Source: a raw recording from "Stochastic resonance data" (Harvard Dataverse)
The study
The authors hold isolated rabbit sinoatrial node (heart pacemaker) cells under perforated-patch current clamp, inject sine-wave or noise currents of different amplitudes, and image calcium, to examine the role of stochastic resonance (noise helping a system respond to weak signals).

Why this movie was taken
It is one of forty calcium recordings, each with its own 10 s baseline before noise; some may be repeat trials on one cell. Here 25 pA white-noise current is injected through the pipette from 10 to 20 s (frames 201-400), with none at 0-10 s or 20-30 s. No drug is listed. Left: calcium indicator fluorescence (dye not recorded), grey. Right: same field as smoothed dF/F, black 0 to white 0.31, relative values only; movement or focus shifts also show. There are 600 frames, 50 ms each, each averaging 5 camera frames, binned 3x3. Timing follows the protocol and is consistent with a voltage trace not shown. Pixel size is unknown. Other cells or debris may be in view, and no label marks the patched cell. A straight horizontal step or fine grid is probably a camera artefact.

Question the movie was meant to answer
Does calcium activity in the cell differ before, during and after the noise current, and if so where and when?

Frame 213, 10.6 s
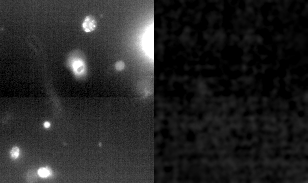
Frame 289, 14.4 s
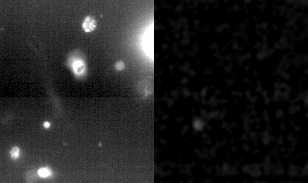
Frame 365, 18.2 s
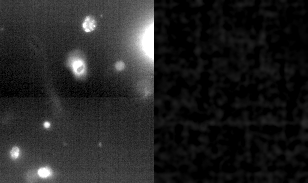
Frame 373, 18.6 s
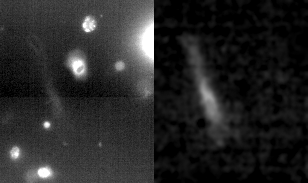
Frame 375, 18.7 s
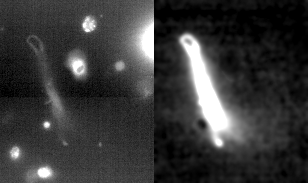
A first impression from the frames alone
Weak rises and first firing may be locked to a replayed noise waveform. Frames: the silent cell gives brief rises near 10.3, 12.3, 14.7, 15.6 and 16.0 s, then fires at 18.6 s. The notes record that another recording in this dataset, under 12.5 pA noise, has rises at many of these moments and also fires at about 18.6 s. Inference: if the same waveform was replayed, particular fluctuations select when the cell fires, so the 8.6 s latency belongs to the stimulus rather than to a slow build-up in the cell. That matters for stochastic resonance, because response across amplitudes would then be measured on one realisation of noise.

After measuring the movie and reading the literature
Different pacemaker cells repeat the same noise response
In three heart pacemaker cells recorded separately under "random" current, small calcium rises come at the same moments after the current starts, so the same noise waveform was probably replayed; a fourth quiet cell agrees only in part, and the cells do not all fire at the same moment.

The decisive tests, comparing injected current or voltage and repeating with new noise in the same cell, could not be run. What follows is calcium timing; the replayed current is inferred from it.

A dormant pacemaker cell that fires 8.6 s into noise invites a story of slow accumulation. Recording 573 does not show one: fluctuations rise in the first second of noise and then stay raised without a ramp, the largest at 15.6 s. The first transient follows at 18.62 s.

Small rises recur at the same times in other cells. 573 and 574 match at r 0.68, against at most 0.36 for shifted traces and -0.04 at baseline. Cell 611, of different shape, magnification and camera rate, matches 573 (0.56) and 574 (0.66); no shift does as well. The signal belongs to the cell: background, bead and displaced masks do not carry it. Averaging and filtering acted on each movie separately and cannot align them. So 2 of 3 other quiet cells agree clearly. The third, 593, matches 611 (0.50) but not 573 (0.17, 18 of 180 shifts as good) and scarcely 574. The 573-611 match leans on one event: without 15.3-16.3 s it falls to 0.36 (2 of 180), while 573-574 holds at 0.59. Two continuously firing cells were uninformative.

Independent noise explains this poorly. Replay in three recordings is the committed reading (93%).

Firing is less certain. Transients in 573, 574 and 593 fall within 0.1 s near 18.6 s, and in 593 and 611 near 14.0 s; four-cell coincidence p is 0.0019 post hoc, but 0.26 without 593. Also, 574 first fired at 10.67 s on half the listed amplitude, 611 missed 18.6 s, and the 15.6 s feature triggered none of four. The waveform appears to offer candidate moments; which one succeeds differs by cell. That excitability, refractoriness or store load selects is untested. The 8.6 s latency is thus neither purely the stimulus nor proof of build-up, and the reader's inference is only partly supported.

The source paper (PMC13174630) reports raised sub-firing signals and awakening under noise, and correlates voltage with calcium within cells; the text read does not mention seed or cross-cell timing, and its supplement was unavailable. The nearest known result is in cortical neurons, where one fixed waveform gives reliable spikes whose pattern changes at bifurcation points (PMC3475656). PMC5834212 and PMC4985147 add state dependence and dependence on the noise sequence. What remains new is an apparent case in pacemaker cell calcium.

If confirmed, cells in these recordings are not independent samples of noise. That would not refute stochastic resonance. Comparing the deposited voltage traces across recordings would settle most of it.

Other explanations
Independent noise and chance alignment: shift, surrogate and baseline tests speak against it; about 3%.
Optical or electrical artefact locked to the protocol: background and bead do not carry the signal and displaced masks lose it; about 3%.
Processing: binning, time averaging, possible depositor filtering, row-background subtraction and the median filter could blur events and widen peaks, but were applied movie by movie and cannot place peaks at the same times in separate movies; baseline passed through the same steps and shows no match. Filter and mask changes do not remove it. Duplicated frames limit timing to about 0.1 s.
Repeat trials on one cell: 573, 574 and 611 differ plainly in shape and surroundings; 593 v 574 undecided. Same-cell identity would not by itself repeat small rises.
Slow build-up before firing in 573: fluctuations are raised from the first second with no steady ramp, and median fluorescence is flat or slightly down before firing. A hidden change in voltage or store load is not excluded; about 30% as a contributor, compatible with replay.
Shared slow drive only: does not predict sub-second matching at zero lag; about 2%.

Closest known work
PMC3475656 (opened, passages; nearest): cortical neurons given one fixed fluctuating waveform at scaled amplitudes; reliable spike times, with different spike patterns at bifurcation points. Same principle. Differs: neurons, voltage, deliberate repeats in one cell. Left as new: an apparent case in cardiac pacemaker cells, in calcium, across cells, below firing, and what it means for a stochastic resonance dataset.
PMC13174630 (opened): source study; same cells and noise; no cross-cell timing found.
PMC5834212 (opened, passages): thalamic cells under frozen noise respond reproducibly; membrane state changes what fires.
PMC4985147 (opened, passages): stochastic resonance in sensory neurons with different random sequences; one might fail where another worked.
PMC9059386 (opened, passages): review of noise in cardiac pacemaking; no frozen-noise test in the passages found.
Mainen and Sejnowski 1995: seen only in a reference list.

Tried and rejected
Chance, field-wide artefact, bead motion and displaced masks. Locking of firing in 616 and 618: not found. 573-593 and 574-593: no clear match in any variant. Without the 15.6 s event, 573-611 falls to 0.36 (2 of 180) and 611-593 to 0.46 (2 of 180); without 12.35 s too, 0.32 (3 of 180) and 0.48 (3 of 180), while 573-574 stays at 0.50 (0 of 180). Firing coincidence without 593, or at looser tolerance, is weak or absent. Latency belonging wholly to the stimulus: rejected. Not opened: 609 and 637 (limit of five movies reached).

